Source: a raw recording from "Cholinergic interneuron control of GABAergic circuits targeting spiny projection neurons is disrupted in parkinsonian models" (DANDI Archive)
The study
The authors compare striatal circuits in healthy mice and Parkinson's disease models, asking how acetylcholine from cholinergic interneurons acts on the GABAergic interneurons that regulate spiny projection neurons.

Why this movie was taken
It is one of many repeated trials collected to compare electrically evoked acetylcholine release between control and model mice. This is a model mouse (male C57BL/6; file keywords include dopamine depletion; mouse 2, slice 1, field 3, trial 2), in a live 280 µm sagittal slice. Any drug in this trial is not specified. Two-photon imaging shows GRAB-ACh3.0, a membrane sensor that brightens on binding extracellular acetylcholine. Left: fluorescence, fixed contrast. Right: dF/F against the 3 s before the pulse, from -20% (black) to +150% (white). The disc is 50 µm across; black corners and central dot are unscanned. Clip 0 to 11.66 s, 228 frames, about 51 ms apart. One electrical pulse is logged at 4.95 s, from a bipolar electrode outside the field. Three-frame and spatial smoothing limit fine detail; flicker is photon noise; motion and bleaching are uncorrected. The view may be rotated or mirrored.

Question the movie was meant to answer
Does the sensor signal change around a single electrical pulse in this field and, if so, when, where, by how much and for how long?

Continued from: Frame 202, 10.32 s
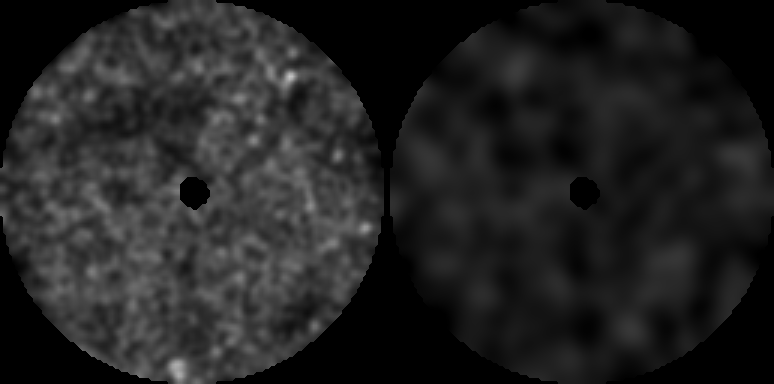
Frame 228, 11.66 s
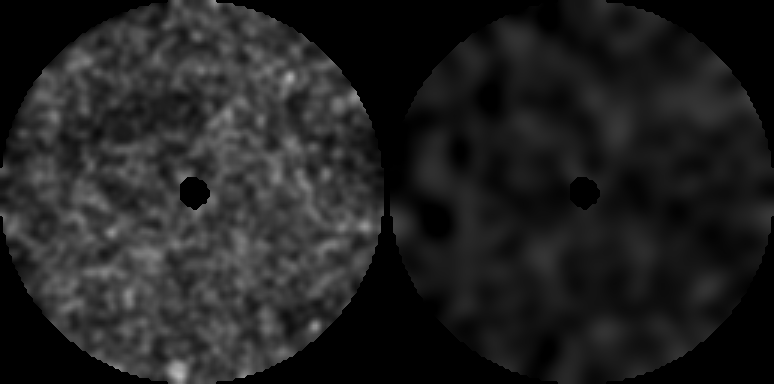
Extracellular acetylcholine shows no second release or distinct field-wide undershoot to the end of the clip, 6.7 s after the pulse. Mean sensor dF/F stays near -4%, a level that slow bleaching explains, with total resting fluorescence down by about 10% over the clip. At 11.66 s several patches on one side, toward the rim, drop to about -20% beside slightly brighter ones. The tissue has not measurably moved, and the last frame has fewer neighbours to average with, so photon noise explains this better than locally reduced release.

The field thus gave one transient: a near-synchronous rise around the pulse, a crest averaging about 92% dF/F, halving about every 135 ms, and near-baseline levels within 0.8 s. Cholinergic axons in this dopamine-depleted slice can clearly release together, and clearance, probably by acetylcholinesterase, then ends the signal. Whether depletion changed its size or duration needs control mice and repeated trials.

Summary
Cholinergic axons branch densely through striatal neuropil, and acetylcholinesterase rapidly destroys what they release, so extracellular acetylcholine reflects release against breakdown. GRAB-ACh3.0 showed no synchronized release through 4.83 s, though unsynchronized tonic release could be hidden. Around the 4.95 s pulse, acetylcholine rose across the field: central dF/F was about 20-25% at 4.88 s, 75-80% at 4.93 s and 105-110% at 4.98 s, and the field average crested near 92% at 5.03 s. The rim lagged by roughly a frame, probably because of scan order. Many varicosities probably released nearly together. The signal then fell everywhere, to about 45% at 5.19 s and 7% at 5.55 s, halving about every 135 ms. Hydrolysis, diffusion and sensor unbinding probably all shaped this fall. Acetylcholine was near rest by 5.86 s, with no second release. Resting fluorescence drifted down by about 10% over the clip, as in control recordings, most likely by bleaching, and no undershoot stands out from that drift. The tissue shifted by about 0.45 µm with the pulse and settled back over several seconds, too little to account for the response.

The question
Yes: the sensor signal changes once, around the pulse. It is flat apart from slow drift through 4.83 s, rises at 4.88-4.98 s, crests at 5.03 s and returns near baseline by 5.55-5.86 s. The response fills nearly the whole field, weakest in the dim band and sensor-poor patches. It averages about 92% dF/F at its crest, halves in about 135 ms, and lasts about 0.6-0.9 s; a residue of 2-3% may outlast this. Three-frame smoothing explains the signal preceding the logged pulse; the underlying rise may occupy a single scan. One trial cannot show an effect of dopamine depletion. Two control fields from the same study peaked near 40% and 80% and halved in about 140 and 270 ms, so field-to-field differences are large.

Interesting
The whole neuropil responded, but not quite evenly. Several patches stood 30-50 points above the average near the crest and kept part of that lead as they faded, more than photon noise or the tissue shift explains. They may mark stronger local release, or a better ratio of sensor to background light. I am fairly sure the pattern is real and unsure of its cause. Repeated trials in the same field, a saturating dose of acetylcholine to map sensor capacity, and labelled cholinergic axons would test this, while tetrodotoxin would show whether the response needs axonal spikes.

One decay described most of the return. Clearance may be efficient after dopamine loss, or sensor unbinding may set the rate. A control field with less than half the peak fell equally fast, but two other fields fell more slowly, so the sensor alone does not fix the rate everywhere. In other striatal slices, inhibiting acetylcholinesterase lengthened this sensor's decay [PMC13449880]. I am moderately sure of the decay shape and unsure of its cause. A partial acetylcholinesterase block, compared with sensor off-kinetics measured by brief acetylcholine application, would separate these.

No undershoot beyond the drift followed the pulse. Cholinergic interneurons may not have paused, perhaps because dopamine was depleted, but low tone, bleaching and noise could hide a dip. My confidence in this interpretation is low. Recording interneuron firing during imaging, averaging trials with bleaching measured in unstimulated sweeps, measuring tone with a muscarinic antagonist that blocks the sensor, and comparing controls with and without D2 blockade would test it.

